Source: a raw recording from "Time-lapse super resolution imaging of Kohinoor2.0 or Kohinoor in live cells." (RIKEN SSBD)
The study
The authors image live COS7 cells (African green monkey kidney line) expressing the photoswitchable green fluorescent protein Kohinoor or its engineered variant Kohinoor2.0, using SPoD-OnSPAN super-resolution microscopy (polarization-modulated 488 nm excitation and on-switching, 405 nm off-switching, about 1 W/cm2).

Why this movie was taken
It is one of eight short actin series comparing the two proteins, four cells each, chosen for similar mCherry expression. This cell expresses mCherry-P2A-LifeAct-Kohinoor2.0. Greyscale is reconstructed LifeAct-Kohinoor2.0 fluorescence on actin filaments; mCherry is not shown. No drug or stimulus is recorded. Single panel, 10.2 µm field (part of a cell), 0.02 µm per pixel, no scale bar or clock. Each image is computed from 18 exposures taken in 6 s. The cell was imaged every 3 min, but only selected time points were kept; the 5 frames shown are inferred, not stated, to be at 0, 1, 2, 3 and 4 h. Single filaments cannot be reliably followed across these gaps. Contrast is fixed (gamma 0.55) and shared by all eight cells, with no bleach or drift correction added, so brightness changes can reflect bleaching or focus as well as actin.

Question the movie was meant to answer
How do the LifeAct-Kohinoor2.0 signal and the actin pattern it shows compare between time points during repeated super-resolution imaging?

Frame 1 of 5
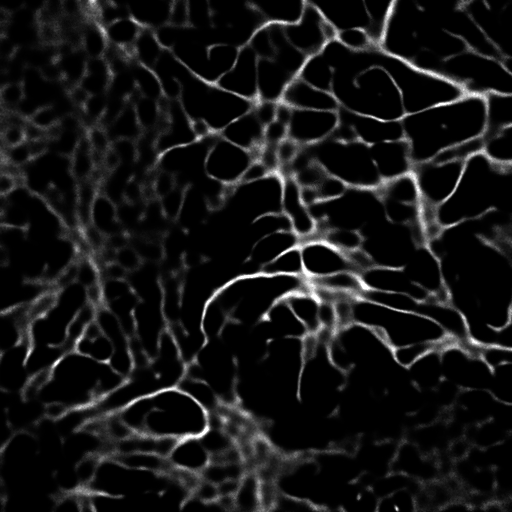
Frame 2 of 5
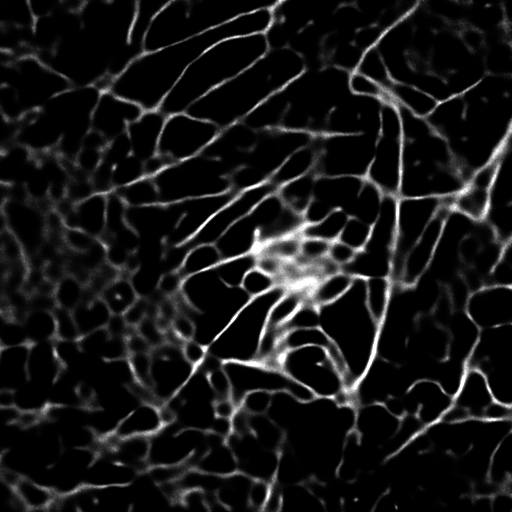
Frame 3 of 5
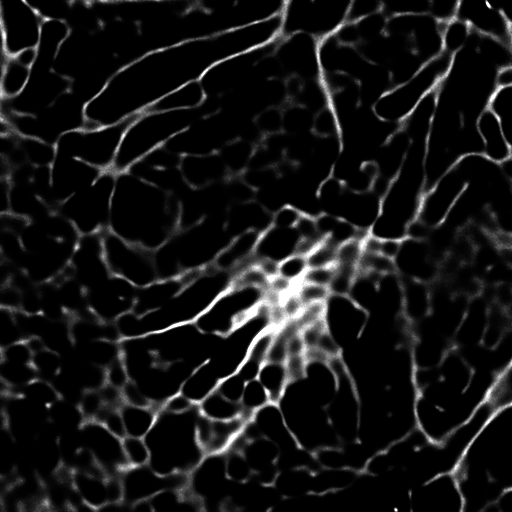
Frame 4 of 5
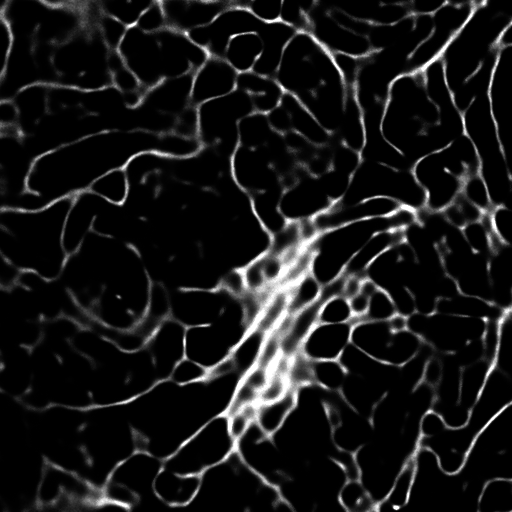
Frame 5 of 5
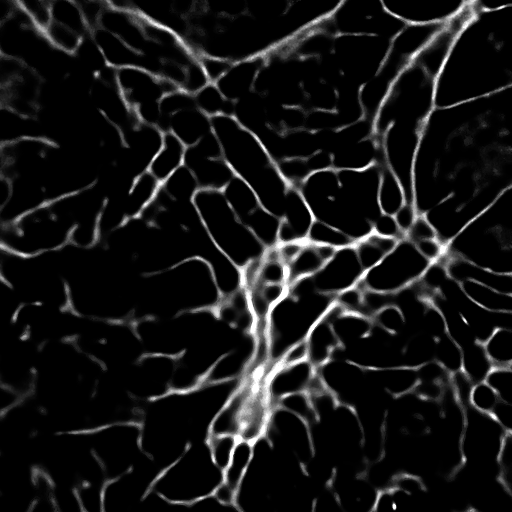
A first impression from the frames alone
The dense actin site seems to advance along its own axis, building at one end and opening at the other. The densest actin lies progressively further toward the lower-left end of the structure: hub, patch, larger splayed patch, band filled at its far end, then a compact cluster at that end. By eye the bright centre moves about 3 µm over the series. In frame 5 the older, upper end is the part that has opened into separate bundles and a ladder of holes, while the newer end stays compact. This suggests a polarised structure with net gain at one end and net loss at the other, not a fixed site that swells and shrinks. If the inferred hourly spacing is right, this is below 1 µm per hour, far slower than typical cortical actin flow, so the cell might be moving an organising site (adhesion, membrane domain or nucleator cluster) and not the filaments. Stage drift, cell movement or independent patches could also give this order in only five frames.

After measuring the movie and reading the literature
Dense actin patch lengthens one way, then thins
In one cell, a dense actin patch spread about 3 µm further in one direction over some four hours while its fainter outline stayed put at the other end, and the densest part was last seen at the newer end; one cell cannot show that it travelled.

The tests that would decide whether this site travels cannot be run: the 3 min frames, a fiducial and molecular markers are missing. What follows rests on one patch in one cell, seen five times.

The dense actin does spread toward the lower left. Its lower edge extends by about 3 µm, almost all after frame 2, in 15 of 15 defined threshold variants. Its centre of mass shifts by only about 1.2 µm, in strict order in 13 of 18 variants. The brightest point does not advance steadily: frames 1 to 2 show no forward step, and the large 3-to-4 step is a switch between two nearly equal lobes (0.390 and 0.379).

At the other end the evidence is mixed. A truly translated control patch moves both edges equally. The real trailing edge shows no advance from frame 2 to frame 5 in 12 of 18 half-maximum and 11 of 15 absolute-threshold variants. In the remainder, with narrow strips or high thresholds, it jumps forward, in frame 5 only. The faint outline stays while the dense core is left at the newer end. The upper end loses 47% and the lower 28% in small discs, which fits the reader's description. But neighbouring bright spots in three other movies differ at least as much in 10 of 20 pairs, so this inequality needs no polarity.

Movement of the surroundings matters too. In the last interval the lower lobe and the bottom-left actin shift alike by about 0.4-0.5 µm. Between frames 3 and 4 the upper hub matches a shift to the lower left, which speaks against a fully fixed upper end, while the top-right actin moves the opposite way, so rigid stage drift is not enough. Earlier drift is unmeasurable.

I favour a lasting patch that gained a lobe on one side and then thinned unevenly (about 60%); separate patches forming side by side are the main rival. None of five other movies shows the full sequence, but 3 of 4 lasting clusters in two of them show an ordered shift of 0.7-0.8 µm. Order alone is therefore ordinary.

Excerpting could have produced the appearance: hourly frames selected from a 3 min series can turn separate events into an apparent advance. Reconstruction from 18 exposures, gamma and saturation could change how open or compact dense actin looks, but not the one-sided extension, which a binary measure also shows.

The source paper uses these cells to compare brightness and clarity (PMC8350982). Translocation by front assembly and rear disassembly is known, including in COS7, but far faster (PMC13400641). Mechanism here is untested.

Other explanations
1. Neighbouring patches that form and fade, giving an apparent order: about 22%. For: two lobes; most fine structure does not register between frames; uneven loss between neighbours is common (10 of 20). Against: bridging density in frames 4 and 5.

2. Travelling polarised site (first reader): about 8%. For: ordered centre of mass in 13 of 18; core trailing edge advances in frame 5; upper loss larger; hub shift toward the lower left in frames 3-4. Against: no trailing advance before frame 5, upper lobe undiminished in frame 4, unlike the translated control. All loss rests on one interval.

3. Drift or cell movement as main cause: about 10%. For: in frames 4-5 the lower hub (-16,+16; r 0.41, null maximum 0.35) and bottom-left block (-8,+22; r 0.37, null maximum 0.27) move alike, as the lobe peak does (-11,+17), about 0.4-0.5 µm. Whole-field 0.147 exceeds null 0.12, but 0.106 with the hub masked does not. Against: upper hub (0,+2) in that interval, r 0.31 equal to its null 95%; in frames 3-4 the top-right block moves the other way (+8,-36). Only 4 of 32 block tests exceed the null maximum. Drift in frames 1-3 is unmeasurable.

4. Bleaching, saturation, focus or reconstruction: not the cause of one-sided extension; could add to the frame 5 thinning.

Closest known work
PMC13400641 (opened, passages; nearest): actin bundles and meshworks, also in COS7, translocate by front polymerisation and rear disassembly. Same idea as the first reader's; there it is shown by speckles, at about 2.0 µm/min for bundles, against under 1 µm per inferred hour here. Left as new: at most a slower, patch-sized example, not demonstrated here.

PMC8610420 (opened, passages): treadmilling stress fibres gain adhesions and actomyosin at the front in migrating Drosophila follicle cells; different structure, dependent on migration.

PMC5316839 (opened, passages): vortices, stars and asters at the base of HeLa cells, Arp2/3-driven; similar-looking hubs, no hours-long axial movement in the passages read.

PMC5708734 (opened, passages): sub-micron cortical actin clusters; much smaller than this patch.

PMC8350982 (opened): source of the recordings; no analysis of patch movement in what I read.

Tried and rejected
- Tests the travelling-site claim needs and that cannot be run here: the 3 min frames (identity and direction), a fiducial (drift), adhesion, Arp2/3 or myosin markers and speckles (mechanism).
- Whole-field registration: frames 1-4 at or below the between-movie null (95% 0.12); 4-to-5 is 0.147, lost with the hub masked.
- Low-pass registration gives a downward shift at every interval but follows the hub itself: circular.
- Specks as fiducials: mostly short filament pieces, none usable.
- Nearest-neighbour linking of maxima follows the upper lobe throughout, net 0.6 µm, so the choice of lobe decides whether the site 'moves'.
- Trailing edge as a single number: it depends on threshold and strip width, so all variants are counted.

